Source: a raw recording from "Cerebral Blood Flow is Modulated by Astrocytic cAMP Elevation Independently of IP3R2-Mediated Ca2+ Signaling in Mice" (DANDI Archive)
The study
Astrocytes wrap the brain's blood vessels. The authors ask whether raising astrocyte cAMP changes vessel diameter, and whether that needs calcium release through the IP3 receptor type 2. cAMP is raised with bPAC, a bacterial enzyme that makes cAMP under blue light, expressed in mouse cortical astrocytes by AAV.

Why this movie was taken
It is one of many recordings, from the control group compared with bPAC mice. The mouse is a female C57BL/6j, 11 weeks old, under ketamine-xylazine. Somatosensory cortex is seen from above with a one-photon macroscope (560 nm excitation). A red astrocytic calcium indicator brightens as calcium rises; vessels are dark and single cells are not resolved. Left: fluorescence. Right: smoothed change from the first 14 s (mid-grey none, white brighter, black dimmer; -20% to +20%). Blood volume, movement and bleaching also alter brightness; neither motion nor bleaching was corrected. A 25 ms blue pulse is expected at about 14 s, but its time is not stored or clearly visible here. The clip runs 0 to 89.4 s, an excerpt of a longer recording, with three raw frames averaged per frame (about 0.6 s). Spatial scale is not recorded; the view may be rotated or mirrored.

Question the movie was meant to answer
In a control mouse, does the astrocyte calcium signal or the appearance of the vessels change around a brief blue-light pulse, and if so when and where?

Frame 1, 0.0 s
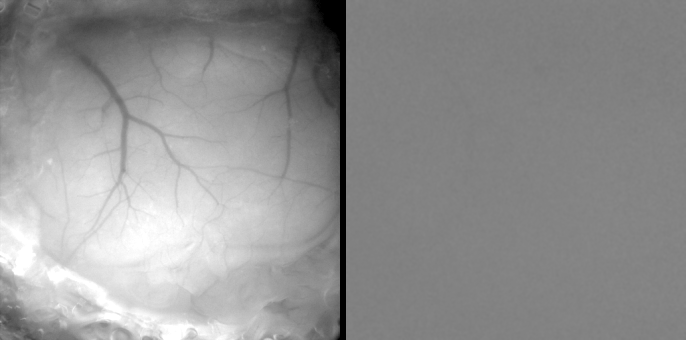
Astrocytes tile the cortex beneath this branching network of surface vessels, and their endfeet wrap the vessels that dive into the tissue. Haemoglobin absorbs at 560 nm, so the vessels appear as dark trees against the pooled indicator fluorescence of many astrocytes; the frame alone does not securely separate arteries from veins. In other work, astrocyte calcium rises largely when Gq-coupled receptors, driven for instance by noradrenaline, generate IP3 and open IP3R2 on the endoplasmic reticulum. Endfeet can also release vasoactive signals, while smooth muscle sets arterial diameter.

The study asks whether astrocyte cAMP feeds into this control. This mouse belongs to the control group, so a blue pulse should not raise cAMP through bPAC; it tests what light, anaesthesia and spontaneous activity do on their own.

The astrocyte population shows no bright calcium hotspot or wave. The change map compares this frame only with the first 14 s, so its near-uniform grey cannot tell whether every astrocyte is at rest. The large vessel reads slightly darker than its surroundings, as does one tiny spot beside the lower end of the short upper vessel, by about half a percent. Ketamine-xylazine probably helps keep activity low, since anaesthesia dampens astrocyte calcium in other studies (PMC8172593). The uneven raw brightness, including the glaring window margin, reflects expression, illumination and surface tissue rather than calcium activity.

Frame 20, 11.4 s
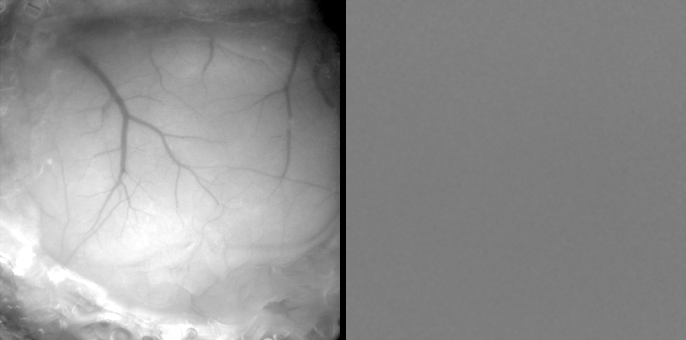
The astrocyte population makes no widespread calcium rise in this pre-pulse baseline, but one small site does brighten. Beside the lower end of the short upper vessel, a tiny spot goes from about 0.5% dimmer than its surroundings to 0.3% brighter within ten seconds, without spreading. A spontaneous calcium rise in one or a few astrocytes would fit, though cells are not resolved.

Elsewhere the indicator signal sinks slowly, by about 1% since the first frame, most between the two vessel trees and hardly at all near the upper margin. A gradual, diffuse decline without borders is more likely bleaching of the indicator, or a small rise in blood volume absorbing more light, than synchronised astrocyte calcium loss.

The surface vessels keep their calibre, so their smooth muscle is probably holding a steady tone. Along the main tree and, more weakly, the second, they go from slightly darker than the nearby cortex to slightly paler, because they dim less than it does. No sideways shift accompanies this. Less bleachable signal over vessels, or a little less or better oxygenated blood, could explain it. Any response to the pulse must stand out from these drifts, which are already under way.

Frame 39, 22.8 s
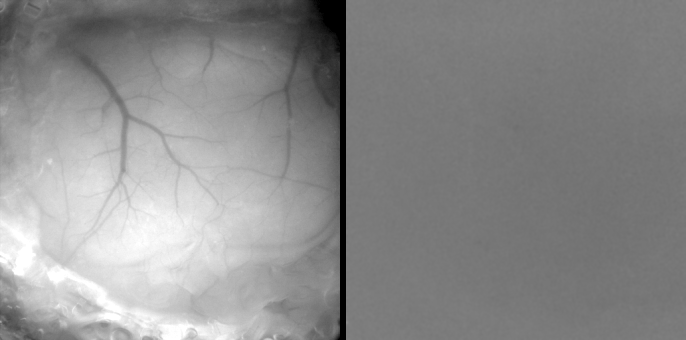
The astrocyte population shows no widespread calcium rise across the expected pulse time, and no wave starts at a vessel. A few tiny sites instead lose signal. The spot beside the short upper vessel peaks near 10-11 s and then falls; one beside the right branch of the main tree and a pair below that tree lose roughly half a percent or more relative to their surroundings. Those declines began before 14 s, so they are not light responses. They would fit single astrocytes coming down from raised calcium.

The cortex as a whole barely changes from 11 to 15 s, then dims by about 0.7% between 17 and 21 s, reaching 1-2% below baseline. The window margin dims much less in that dip, so illumination alone does not explain it. The paler vessels briefly darken toward the cortex at 21-22 s in both trees. A slight rise in blood volume or fall in oxygenation would do both. It starts three seconds or so after the expected pulse, but one small dip cannot be tied to the light.

The surface vessels keep their apparent calibre. Underneath the dip, the slow fading probably remains indicator bleaching. So far, this control offers no clear evidence that the light pulse drives astrocyte calcium or arterial tone.

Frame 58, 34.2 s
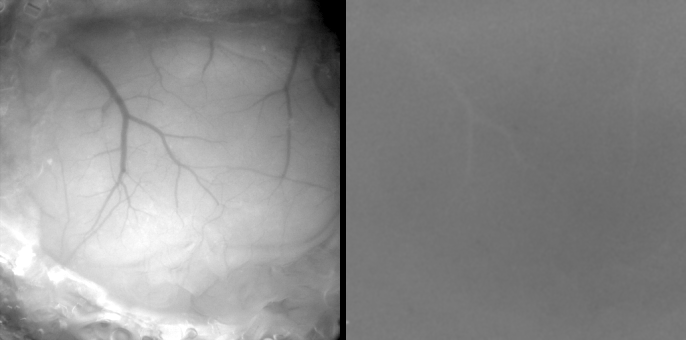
The larger surface vessels stand out increasingly from the surrounding cortex. Their pale trace, present faintly since before the expected pulse, resumes growing after about 22 s and is distinct by 32-34 s along the main tree and, more weakly, the second. The vessels have dimmed too, but less than the cortex, which has reached nearly 3% below baseline between the trees.

Slightly less blood or better oxygenated blood would reduce absorption and could produce this, since oxyhaemoglobin absorbs less at 560 nm. Uneven bleaching may also contribute, if light collected over vessels includes more background that does not bleach. The trace lacks paired light and dark edges, so sideways movement is unlikely, and apparent vessel calibre stays within about half a percent, which argues against clear narrowing.

The cortex does not fade evenly: it pauses from about 21 to 31 s, then sinks again. Astrocytes still show no new patch or wave of calcium rise. The small sites beside and below the main tree settle at a lower level by about 25 s, while the one near the short upper vessel keeps falling. Since the vessel trace began before the pulse and grows gradually, it is not a light response.

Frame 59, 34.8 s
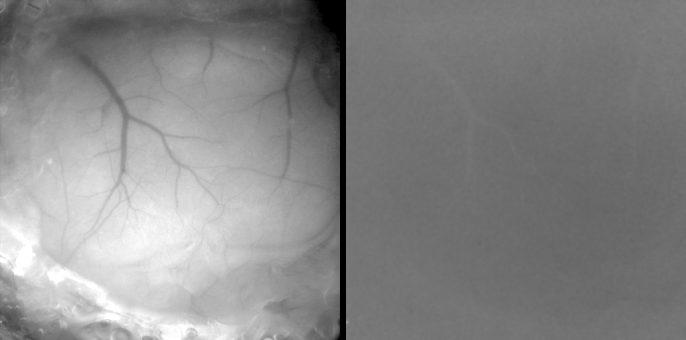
The astrocytes and vessels show no new event in this 0.6 s step. The cortex reads about 0.6% darker almost everywhere at once, with no focus or moving front, after starting to fall more steeply about a second earlier. The window margin falls by nearly as much as the cortex. Astrocyte calcium usually changes over seconds and from local sites, and blood volume should alter cortex more than margin, so a small drop in the exciting light is the most likely cause. Bleaching alone should be more gradual.

The pale trace along both vessel trees keeps practically the same strength. A dimmer lamp would leave that contrast unchanged, because vessel and cortex lose the same fraction of their light. Apparent calibre is unchanged, so there is no sign that smooth muscle altered its tone in this step.

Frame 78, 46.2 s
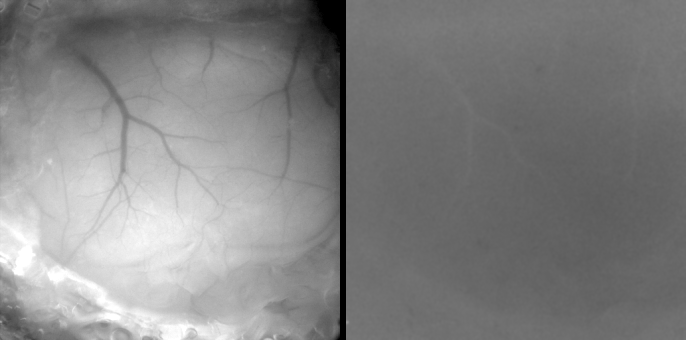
The astrocyte population still shows no widespread calcium rise. From 34.8 to 46.2 s the cortex keeps dimming, to nearly 5% below baseline in the territory between the two vessel trees and about 2% toward the upper margin. The field-wide drop at 34.8 s does not recover, which suits a lasting change in excitation better than a breath or heartbeat. Otherwise the gradient has kept the same layout since before the expected pulse, so uneven bleaching remains the simplest explanation, with a slow rise in blood volume or fall in resting calcium still possible. The small site near the short upper vessel continues to lose signal, to about 1% below its surroundings.

The surface vessels show no sustained response. Their pale trace strengthens to about 40 s, weakens at 42-44 s along both trees together, and partly returns by 46.2 s, while apparent calibre stays steady. Progressive arterial constriction should strengthen the trace steadily. The cortex dims a little faster as the trace weakens, so a passing change in blood volume or oxygenation, laid over the slow fading, fits at least as well as focus.

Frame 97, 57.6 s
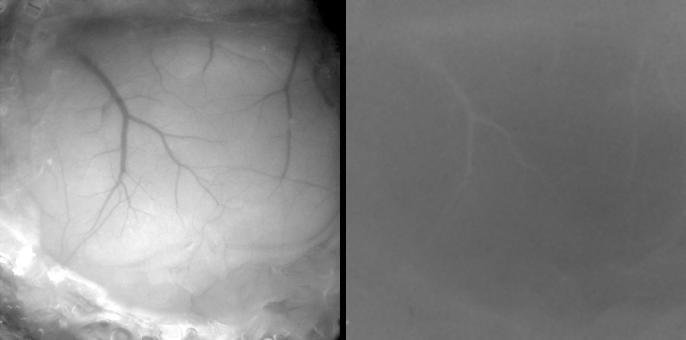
The astrocyte population still shows no calcium rise: over these eleven seconds the cortex sinks from nearly 5% to about 5.6% below baseline in the territory between the two trees, with no patch or front. The layout is unchanged, with less loss toward the upper margin, so the pre-pulse drift continues more slowly. Bleaching remains the most likely cause, though blood volume or resting calcium could contribute. The sites that dimmed around the expected pulse stay at their lower level.

The vessels' pale trace grows again, from about 0.5% to 0.7% above the change in the adjoining cortex, and is clear from 54 to 57.6 s along the main tree, its branches and, more weakly, the second vessel. If vessel regions hold less bleachable indicator signal, contrast with the fading cortex would build in just this way. Slightly less or better oxygenated blood would also lighten vessels. Apparent calibre stays within about half a percent, so constriction is not supported. Because this build-up continues one already present before the expected pulse, it is not evidence for a light-driven response.

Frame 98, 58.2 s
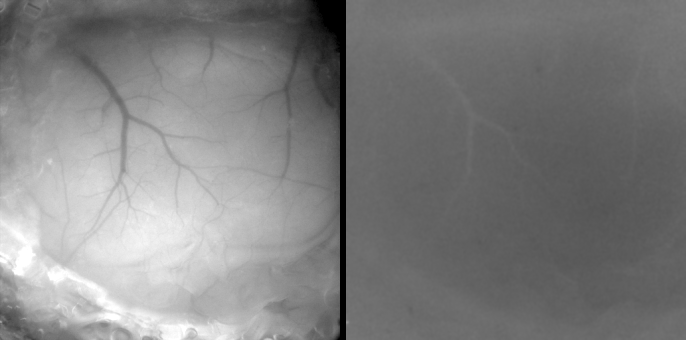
The astrocyte population and the surface vessels do nothing new in this 0.6 s step. The cortex reads at most a fraction of a percent darker, mainly toward the side of the main vessel tree, with no focus or moving front. That is no larger than the frame-to-frame flicker seen earlier, so it is not evidence that astrocyte calcium fell.

The pale trace stays on the main trunk and both its branches at about the same strength, and remains faint along the second vessel. Its persistence fits the slow build-up described at 57.6 s, but one more frame cannot separate unequal bleaching from slightly less, or better oxygenated, blood in these vessels. Raw calibre looks unchanged, so there is still no visible sign that smooth muscle has altered its tone, though changes finer than this view resolves could be missed.

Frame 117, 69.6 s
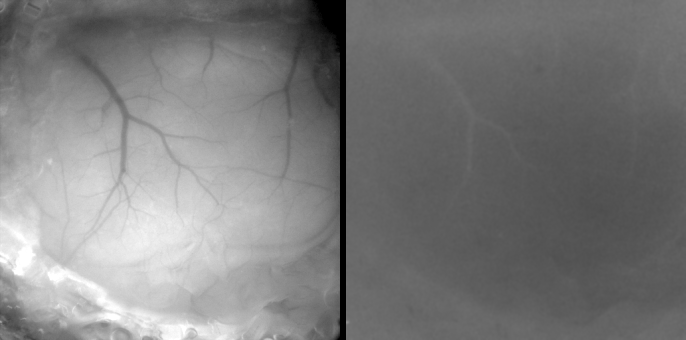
Two small sites of cortex brighten together, the clearest candidates so far for local astrocyte calcium rises. One lies below the main tree, the other between its trunk and the short upper vessel. Both leave baseline at about 58-59 s, reach half height by 60 s and stand roughly 0.7% above their surroundings by 64-70 s. Neither spreads beyond a small spot. A rise this slow and smooth suits a calcium surge in one or a few astrocytes, diluted by light from cells above and below; spontaneous surges in superficial astrocytes of anaesthetised rats have a median duration of 22 s (PMC2424136). A drifting particle would be less likely to rise in place at two distant sites. Their shared onset could reflect a common neuromodulatory drive, but that is a guess and coincidence is possible. Coming some 45 s after the expected pulse, they are unlikely to be light responses.

The population still mounts no widespread rise. The cortex sinks from about 6% to 7% below baseline between the vessel trees in the same layout, so bleaching remains the likeliest main cause.

The vessels' pale trace holds steady on both trees without strengthening, and apparent calibre is unchanged.

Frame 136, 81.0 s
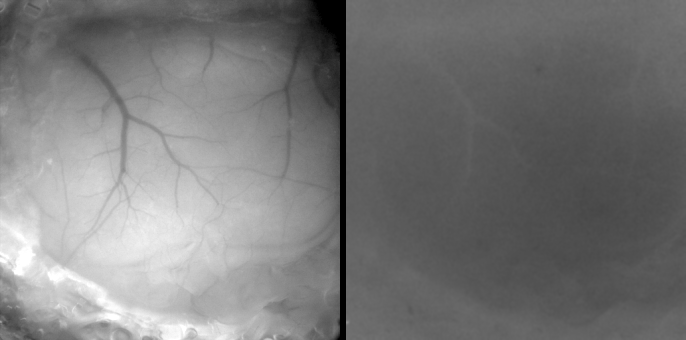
The two small bright sites run the later part of their courses. The one below the main tree peaks near 70 s, falls smoothly through half height at about 77 s and is close to baseline by 81 s; the one between the trunk and the short upper vessel fades more slowly and is still clearly raised. One continuous rise and fall lasting about twenty seconds resembles a spontaneous astrocyte calcium surge, which averaged 25 s in anaesthetised juvenile rats (PMC387267), more than flickering debris. Neither event spreads into neighbouring tissue, so no calcium wave forms. Without cellular resolution the source remains probable, not shown.

The cortex as a whole loses about another percent, reaching nearly 8% below baseline between the vessel trees, in the same smooth layout as before the expected pulse. Continued indicator bleaching is still the best explanation, although blood volume or resting calcium could contribute.

The vessels' pale trace is strongest around 71-75 s and then weakens on both trees to 81 s, while the cortex dims a little faster and apparent calibre stays steady. Progressive constriction would not weaken this way; slightly more or less oxygenated blood could darken both compartments together.

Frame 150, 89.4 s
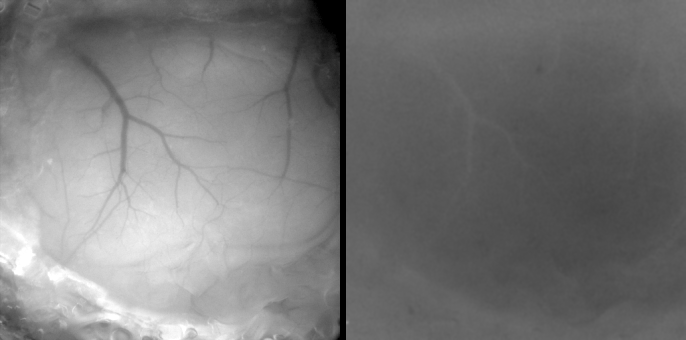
The astrocyte population ends the clip without a broad calcium rise or wave. The small bright site below the main tree has returned to baseline, while the one between the trunk and the short upper vessel is still fading from its rise. The site beside the short upper vessel remains the darkest, about 1.3% below its surroundings; it has dimmed gradually since about 10 s. No vessel is visible there in the raw view, so an astrocyte slowly leaving a calcium rise fits better than a diving vessel, though neither is shown.

The cortex dips at 81.6 s and then recovers slightly, ending about 8% below baseline between the vessel trees, in the layout present before the expected pulse; bleaching remains the likeliest main cause of the overall loss. The vessels' pale trace loses roughly a third of its strength at the same moment on both trees and returns by 88 s, while apparent calibre barely changes. Cortex and vessels darkening together and recovering within seconds suit a passing change in blood volume or oxygenation, with focus still possible, better than sustained constriction.

Over the whole clip, this control shows no clear pulse-locked change in astrocyte calcium or vessel calibre. Small responses could hide beneath the drift, and one animal cannot exclude them.

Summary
Astrocytes wrap cortical vessels with endfeet, and calcium and cAMP inside them could alter the vasoactive signals reaching arterial smooth muscle. This control mouse shows how that system behaves when a blue pulse should not raise cAMP through bPAC. Astrocytes show no widespread calcium rise or travelling wave. Ketamine-xylazine probably contributes, since anaesthesia dampens astrocyte calcium in other work (PMC8172593). A few tiny sites do change, slowly and without spreading, as single astrocytes with spontaneous calcium surges might.

Cortical fluorescence sinks from before the expected pulse: about 2% below baseline at 22.8 s, 5% at 46.2 s, 7% at 69.6 s and 8% at 89.4 s between the two main vessel trees. The unchanged layout fits indicator bleaching. The fall is not perfectly smooth: an added drop at 33-35 s includes the window margin and is probably a change in excitation, while dips near 17-21, 40-44 and 76-82 s probably involve blood.

Surface vessels keep their branching and their apparent calibre to within about half a percent. They turn paler than the nearby cortex because they dim less, a drift that starts before the pulse, levels off near 57 s and dips briefly at about 21, 43 and 82 s on both trees.

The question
I saw no clear change in astrocyte calcium or vessel calibre around the expected pulse. No step or widespread rise occurs at 13-16 s. The cortex dims by about 0.7% between 17 and 21 s, but similar dips come at 40-44 and 76-82 s without any recorded pulse. Small sites losing signal at this time began to do so before 14 s, and the vessel trace was already growing by 11.4 s. In a bPAC mouse of the same dataset, by contrast, the mean signal climbs from about 16 s to roughly 17% above baseline near 21 s.

The movie answers only partly. It argues against a large response, but pulse timing is not stored, drift is uncorrected, and small diameter changes or single-cell calcium events could be missed. One control cannot test bPAC or IP3R2.

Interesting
1. Vessels dim less than cortex along both trees. Over vessels there may be less bleachable indicator signal; the brief dips, when cortex and vessels darken together, suggest changing blood volume or oxygenation, perhaps slow vasomotion. I am sure of the trace, unsure of its cause. A calcium-insensitive fluorophore with reflectance imaging would help.

2. Two distant sites, one below the main tree and one between its trunk and the short upper vessel, brighten together from about 58-59 s, peak near 64-70 s at roughly 0.7%, and fade over the next ten to twenty-five seconds. Their time course resembles spontaneous surges in single astrocytes under anaesthesia (median 22 s in PMC2424136). I am fairly confident that they are real local events and moderately confident that they are calcium. Two-photon imaging, repeated without blue light, would test this.

3. A site beside the short upper vessel brightens until about 10 s and then fades for the rest of the clip; at least three others, beside and below the main tree, fall to a lower level by about 25 s. They may be astrocytes whose calcium was raised at the start. Confidence is low to moderate, because local bleaching or changing blood content is not excluded.

